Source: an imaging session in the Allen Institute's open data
# A thin band of visual cortex responds strongly to fast motion while the rest grows quieter

When stripes swept past this mouse's eye fifteen times a second, its primary visual cortex became quieter than it was in front of a blank screen. Nearly half of the neurons were suppressed. But about 200 µm below the surface, a scattered set of cells responded vigorously, and better than they did to slow stripes. There were 78 of them in that plane. In the plane just 42 µm above, among a similar number of neurons, there were two.

This session shows a cortex that is busy without a stimulus, and in which vision works by removing activity as well as by adding it. An accident underlined the point. Near the end of the hour the cortex stopped responding to the screen, and its suppressed cells became more active.

## The circuit and the experiment

Visual signals travel from the retina through the thalamus to the primary visual cortex, V1. They arrive mainly in layer 4 and the bottom of layer 3, and pass upward to the rest of layers 2 and 3. Inhibitory neurons restrain each step. Layer 1, at the surface, holds only a few neurons, all inhibitory.

The mouse was a male of almost five months whose neurons, excitatory and inhibitory alike, made a calcium indicator confined largely to the cell body. A two-photon microscope followed 3,678 cells in eight planes, each 400 µm square, from 37 to 321 µm deep. Activity is given as ΔF/F, the percentage change in a cell's fluorescence from its slowly updated baseline. It tracks firing but does not count spikes, and here it understates changes in dim cells.

The mouse had no task and was free to run on a disc, which it did on 68% of trials. It saw gratings drifting in eight directions, each for two seconds, with one second of grey between them. In contrast blocks, the gratings drifted at 1 Hz (one stripe cycle per second) and ranged from 5% to 80% contrast. In speed blocks, contrast stayed at 80% and drift ranged from 1 to 15 Hz. The two kinds of block alternated, 14 minutes each, with six minutes of grey at half time. Occasional trials were left blank. The logged stimulus times were one second late and have been corrected, and the last four minutes are treated separately.

The standard properties of V1 were present. The stimulus influenced 99% of cells, and 44% were reliably excited by their best grating in both halves of the session. About two thirds of the cells excited in speed blocks preferred 1 or 2 Hz.

## Fast motion is concentrated at one depth

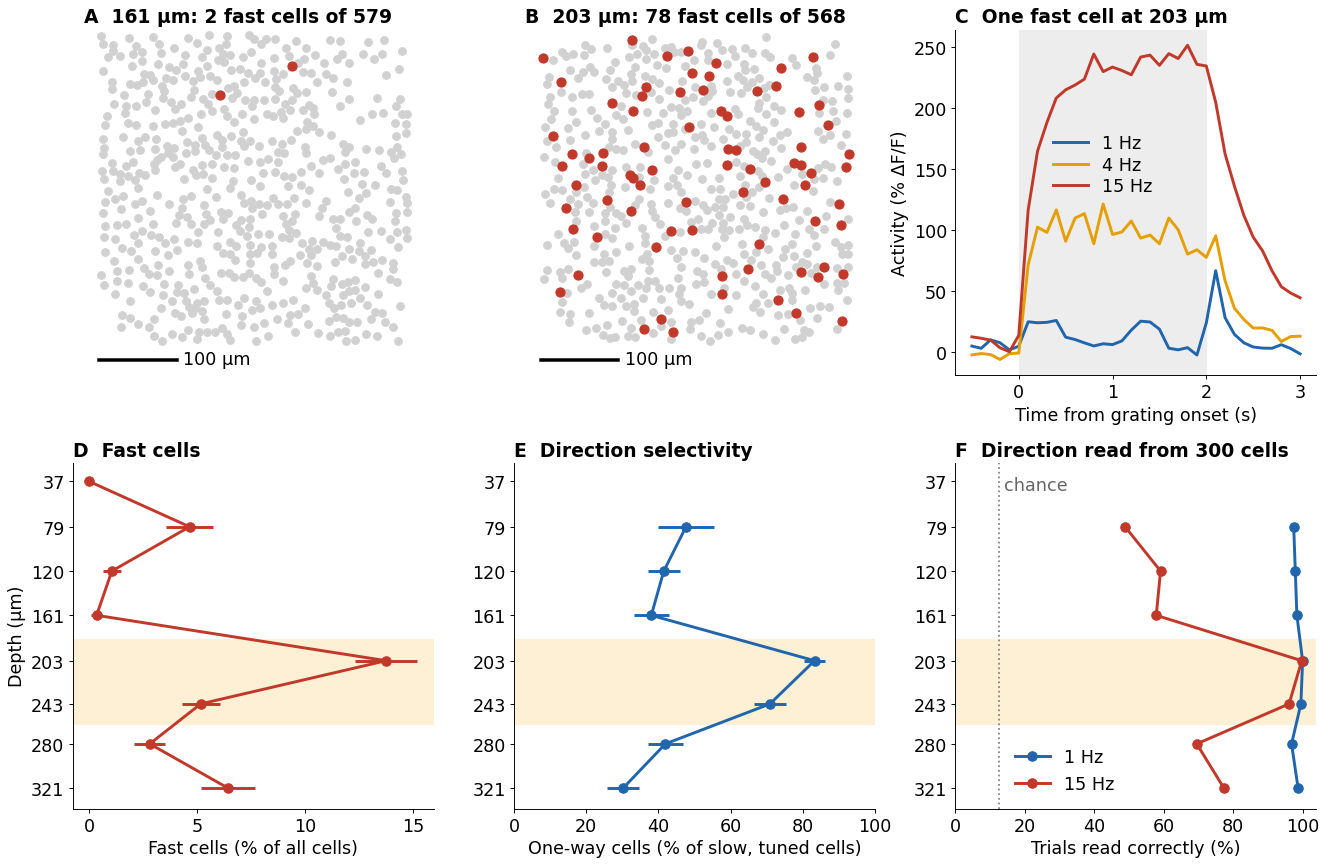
Call a neuron a fast cell if, averaged over directions, it was significantly more active at 8–15 Hz than both at 1–2 Hz and on blanks. There were 175, where shuffled trials rarely gave more than a few. They made up 1% of cells at 120 µm, 0.3% at 161 µm, 14% at 203 µm and 5% at 243 µm (panels A, B and D). Other planes below layer 1 held 3–6%, but those cells responded less. The median best response was 60% ΔF/F at 203 µm, about 30% at 243 and 280 µm, and 13% or less elsewhere.

The 203 and 243 µm planes were also the most selective for the direction of slow motion. Among well-tuned cells preferring slow gratings, 83% and 71% were one-way cells, answering the reverse direction with less than a third of their preferred response. At other depths below layer 1 the share was 30–48% (panel E). About four in five strongly responding cells in the band also rose and fell with each passing stripe, as classical simple cells do. That property faded more gradually with distance from the band. The fast cells themselves mostly signalled the axis of motion: the median one gave 73% as much for the reverse direction and only 8% for the perpendicular.

These differences shape what each depth can report. From 300 cells in any plane below layer 1, the direction of a 1 Hz grating could be read on at least 97% of held-out trials. At 15 Hz the band still gave 96–100%, while the three planes above it gave 49–59% and the two below gave 70–77% (panel F). Chance is 12.5%. The upper planes mostly confused opposite directions, and still reported the axis of motion on about 87% of trials.

The band is unlikely to be an optical accident. Among cells of similar brightness, fast cells were still 12% at 203 µm and under 1% at 161 µm. The peak appeared during both running and stillness. Of 148 fast cells identified in the first half hour, 143 kept their preference in the second.

The probable explanation is that these cells receive direct thalamic input. In anaesthetised mice, V1 is known to favour slower drift than the thalamus does (Camillo and colleagues, 2020). This session suggests that the fast signal enters the cortex and then weakens sharply within tens of micrometres, perhaps because the next synapses tire at high rates or because inhibition overtakes excitation. The band may be the top of layer 4, although its nominal depth is shallow for that layer and no anatomical marker confirms it. Cell size fits the idea: bodies were 10–11 µm across from 79 to 280 µm but 12.5 µm at 321 µm, as if layer 5 had already begun.

## Fast gratings lower the activity of the population

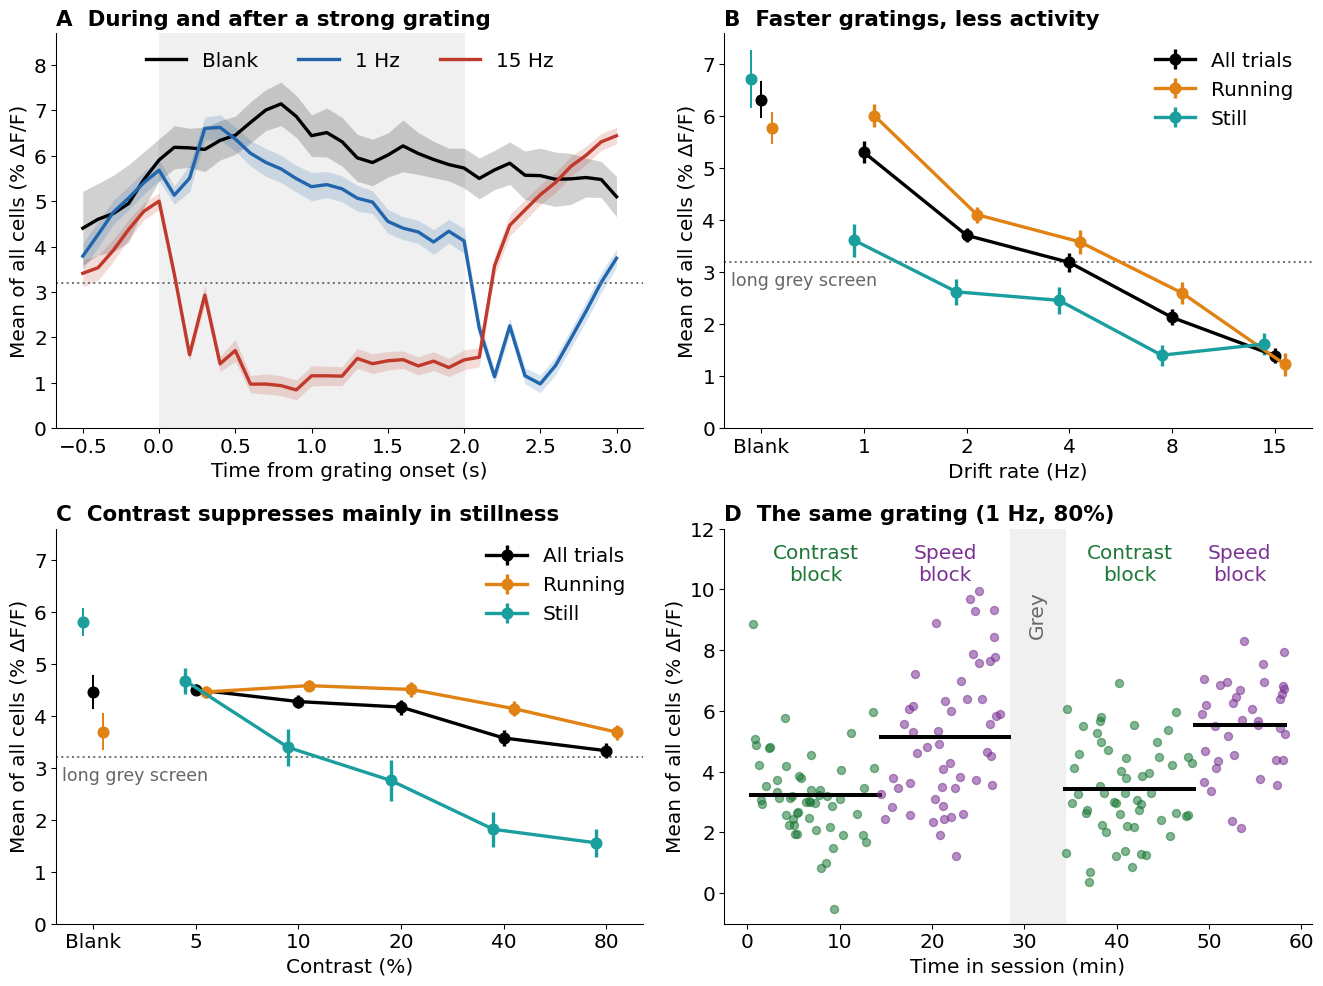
Taking all trials together, no contrast or speed lifted the population's average appreciably above the blanks of the same block. In speed blocks, the average was 6.3% ΔF/F on blanks, 5.2% at 1 Hz and 1.4% at 15 Hz (panel B). At 15 Hz, 47% of cells were significantly suppressed and 9% excited. The 280 µm plane fell from 10.7% to about zero, while the 203 µm plane barely changed, from 6.0% to 5.0%.

Fast gratings suppressed the cortex whether or not the mouse ran, but slow ones did so only when it was still. In contrast blocks, the average went from 4.4% on blanks to 3.3% at full strength (panel C). In stillness it fell from 5.8% to 1.6%. During running it was 3.7% for both, and weaker gratings raised it to about 4.5%.

The reference matters, because the 25 blanks between gratings were themselves unusually active. Against the long grey period, which averaged 3.2%, slow gratings on the whole raised activity or left it unchanged, and only 8 and 15 Hz clearly lowered it.

Across all the 80% gratings, 1,079 cells, or 29%, were significantly below their blank level and 17% were above it; against the long grey period, the shares were 24% and 28%. The share below blank rose from 12% at 79 µm to 50% at 243 µm. Only 157 of these suppressed cells were reliably excited by any grating. They were largely the cells that keep the cortex busy on grey: 53% of the most active quarter were suppressed, against 7% of the least active quarter. Glow from the surrounding tissue does not explain this, since 24% of cells remained suppressed when it was subtracted in full.

The end of a grating had opposite effects depending on its speed (panel A). After 15 Hz, activity climbed from 1.4% to 6.3% within a second. After 1 Hz, it dropped from 4.2% to 1.0% within half a second and only then began to recover.

A plausible mechanism is that a large grating excites a few well-matched cells while recruiting inhibition that reaches nearly all of them. Inhibition that outlasts excitation would produce the dip after slow gratings. Why fast gratings leave no such dip is unknown; they may engage a briefer form of inhibition. Calcium cannot distinguish inhibition from a withdrawal of excitation.

## The background rises during prolonged stimulation

One grating, 1 Hz at 80% contrast, appeared in both kinds of block. The population's activity during it went 3.2%, 5.1%, 3.4% and 5.4% across the four blocks, higher in each speed block than in the contrast block before it (panel D above). Simple fatigue predicts the opposite. The pattern held during both running and stillness, and in the uncorrected fluorescence.

Most of the change was in background activity. Blanks shifted by 1.9 points, or 1.3 allowing for running, whereas the direction-specific part of the response grew by less than 10%. The suppressed cells moved most, from 0.9% to 4.9% for the identical grating, and the immediately preceding trial explained little of it. Against a fixed baseline they went from 1.1% to 4.1%, and most of that rise built up over many minutes rather than at the change of block. When the first speed block gave way to grey, they stayed near 10% for 20 seconds and settled to about 5% within a minute or so.

The circuit may be compensating for being pushed down. But speed blocks always came second after a spell of grey, so stronger suppression cannot be separated from longer exposure. Inhibitory synapses may weaken with heavy use, or silenced cells may recover from their own adaptation. Either is a guess. An unmeasured change in pupil size or alertness could also contribute.

## Some cells prefer the faintest stripes

Contrast changed which cells carried the signal, but even faint gratings were well represented. At just 5% contrast, direction could be read from the whole population on 96% of trials. A sample of 100 cells managed 78%, against 97% at full strength.

In all, 339 cells, or 9%, were excited by faint gratings and responded significantly better at 5–10% contrast than at 80%. The preference was reproducible. Cells that favoured faint gratings in the first half of the session responded in the second half with 15% ΔF/F at the lowest contrast and 5% at the highest, about their level on blanks. A third of the faint-preferring cells favoured one of the eight directions. By the institute's convention it is front-to-back, which is how the world moves when a mouse runs forward.

Millman and colleagues (2020) found this bias in upper-layer excitatory cells and in VIP cells, inhibitory neurons that inhibit other inhibitory neurons. They also found that somatostatin inhibitory cells respond only at high contrast. That arrangement would let faint stimuli through and clamp down on strong ones, and it may operate here. One detail differs. They found no direction bias in deeper excitatory cells, whereas here 35% of faint-preferring cells chose that direction in the upper four planes and 32% in the lower four, with the fewest at 203 µm. Inhibitory cells in this mixed population could account for some of the difference.

## Running quiets the cortex on grey and amplifies its responses to gratings

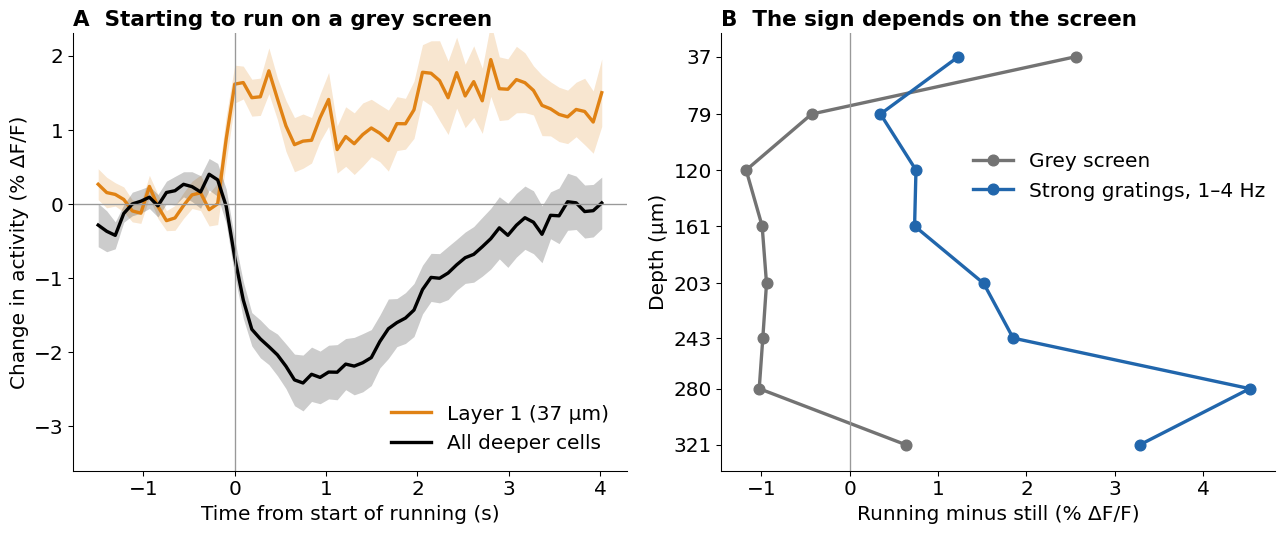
The mouse ran in short bouts, typically under four seconds. On the grey screen, a start was followed by a fall in activity below layer 1 on 24 of 26 occasions. The fall averaged 2.2 points of ΔF/F, was deepest after about 0.75 seconds and faded over three seconds (panel A). About 80% of cells dipped on average, half of them significantly. Layer 1 went the other way, rising by 1.1 points. Twenty-one of its 50 cells increased with running speed, and four decreased. Over whole bouts on grey, the deepest plane also gained slightly (panel B).

With strong gratings of 1–4 Hz on the screen, running raised activity at every depth, by 0.3 points at 79 µm and 4.5 points at 280 µm (panel B). At 15 Hz it did not raise the average. The population's direction-specific response was about 1.3 times larger on running trials in every block. At their preferred gratings, 49% of 1,435 excited cells responded significantly more during running, and 2% responded less. Over all trials the cells were more divided, and depth sorted them. At 79–120 µm, running raised about 18% and lowered about 22%. At 321 µm, it raised 73% and lowered 2%.

Movement of the brain is an unlikely cause of the fall, although it was not measured directly. It would dim cells whatever the screen showed, and should barely alter the diffuse glow between them, which also fell.

The effect of running on V1 is known to depend on visual context (Pakan and colleagues, 2016), although that study found excitatory cells largely unaffected in darkness. Here running lowered the background and raised the signal. Layer 1 cells are candidates for the first effect, since some deliver prolonged inhibition to the dendrites of deeper cells (Abs and colleagues, 2018). Their opposite time course fits that idea without proving it. Running and arousal cannot be separated in this session.

## Responses to slow, strong gratings fade most, and tuning holds over the hour

In well-driven cells, fluorescence late in a 1 Hz grating at 80% contrast was 7–10% lower than early in it. At 10% contrast it was 23% higher, and at 8–15 Hz it was 27–30% higher. That growth need not mean more firing. Calcium signals lingered after each grating, and such a lag alone would make steady firing appear to grow by roughly 20–40%. Firing to faint or fast gratings may therefore have been steady or even declining, while firing to slow, strong ones probably fell by a quarter or more. Repeating a direction on the next trial caused no detectable extra loss.

Across the hour, direction-specific responses on running trials fell by 8–10%. Excited cells kept their preferences, with a median correlation of 0.74 between the two halves. Weak or reversed adaptation has been reported in awake, untrained mice (Keller and colleagues, 2017). The fading seen here could come from synapses that weaken under strong drive and largely recover between gratings.

## For three minutes the cortex stopped seeing

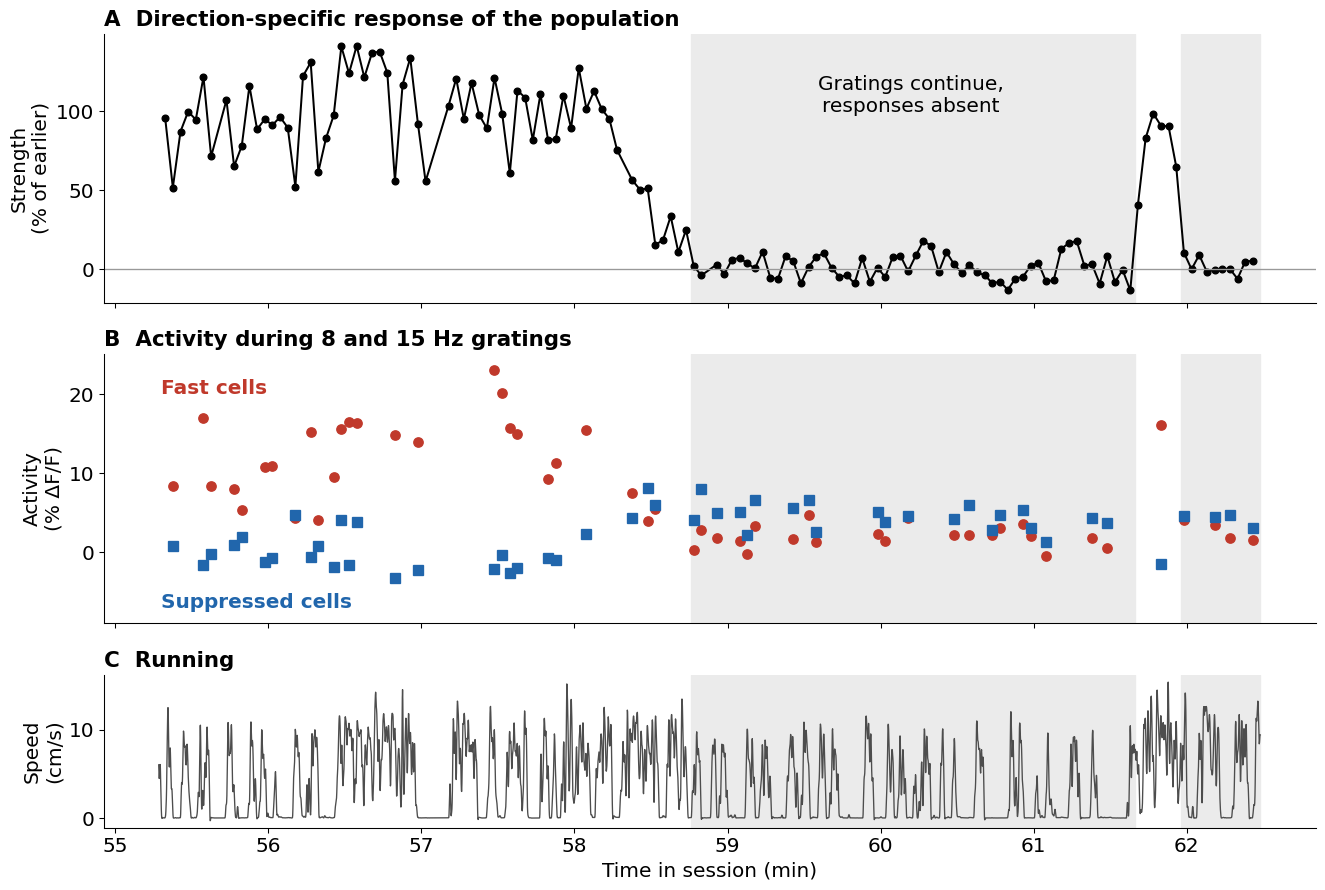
At minute 58, the visual response faded over about 30 seconds. For the next 174 seconds, its direction-specific part stood at 1–3% of its earlier strength. Direction, previously readable on essentially every trial, was read correctly on 8 of 57, which is chance. The response then returned for 18 seconds, with six of six trials correct, and vanished again.

The mouse was awake and still running in bouts. The cells kept their brightness, the focus moved no more than 1.5 µm over the session, and the screen's timing signal continued. The likeliest cause is that the eye closed or was covered, but no eye recording was available to check, and a display fault cannot be excluded.

Suppression disappeared along with excitation. During 8–15 Hz gratings, fast cells dropped from 14% ΔF/F to 2%. Suppressed cells rose from about zero to 4.5%, close to their grey-screen level of 5.0%. The pattern of activity across cells now resembled the grey period, with a correlation of 0.80, compared with 0.16 while the gratings were being seen. Starting to run again lowered activity, on all 18 occasions. So the suppression depends on visual input, whereas the background activity and its dip with running apparently need no patterned vision.

## Three unusual cells

One of the strongest fast cells, shown in the first figure, reached 227% ΔF/F for horizontal motion at 15 Hz. It gave 13% for the same direction at 1 Hz and nothing for vertical motion. An experiment using only slow gratings would have ranked it as unremarkable.

A cell at 161 µm signalled endings. It was almost silent during strong gratings and burst after they vanished, whatever their direction, peaking at 69% ΔF/F 0.3 seconds after a slow one. Only 51 cells, 1.4%, had a clear response of this kind. Rebound from inhibition is a possible source.

Another cell at that depth was active on grey, followed running and was shut down by strong gratings, a profile typical of VIP cells. Around minute 24, as the mouse began a spell of fast running, it became far more active and stayed so. Its average was 7% before the change and 28% in the second half of the session, while the surrounding tissue was steady. A lasting change in its excitability is possible, but one cell cannot establish a cause.

## What remains open

These results come from one column of cortex in one mouse, with one stripe width and no labels for cell type. The sharp step between 161 and 203 µm is the finding most worth seeking in other animals. If it marks the edge of the thalamic input zone, then 15 Hz gratings would offer a simple way to locate that edge in the living brain.

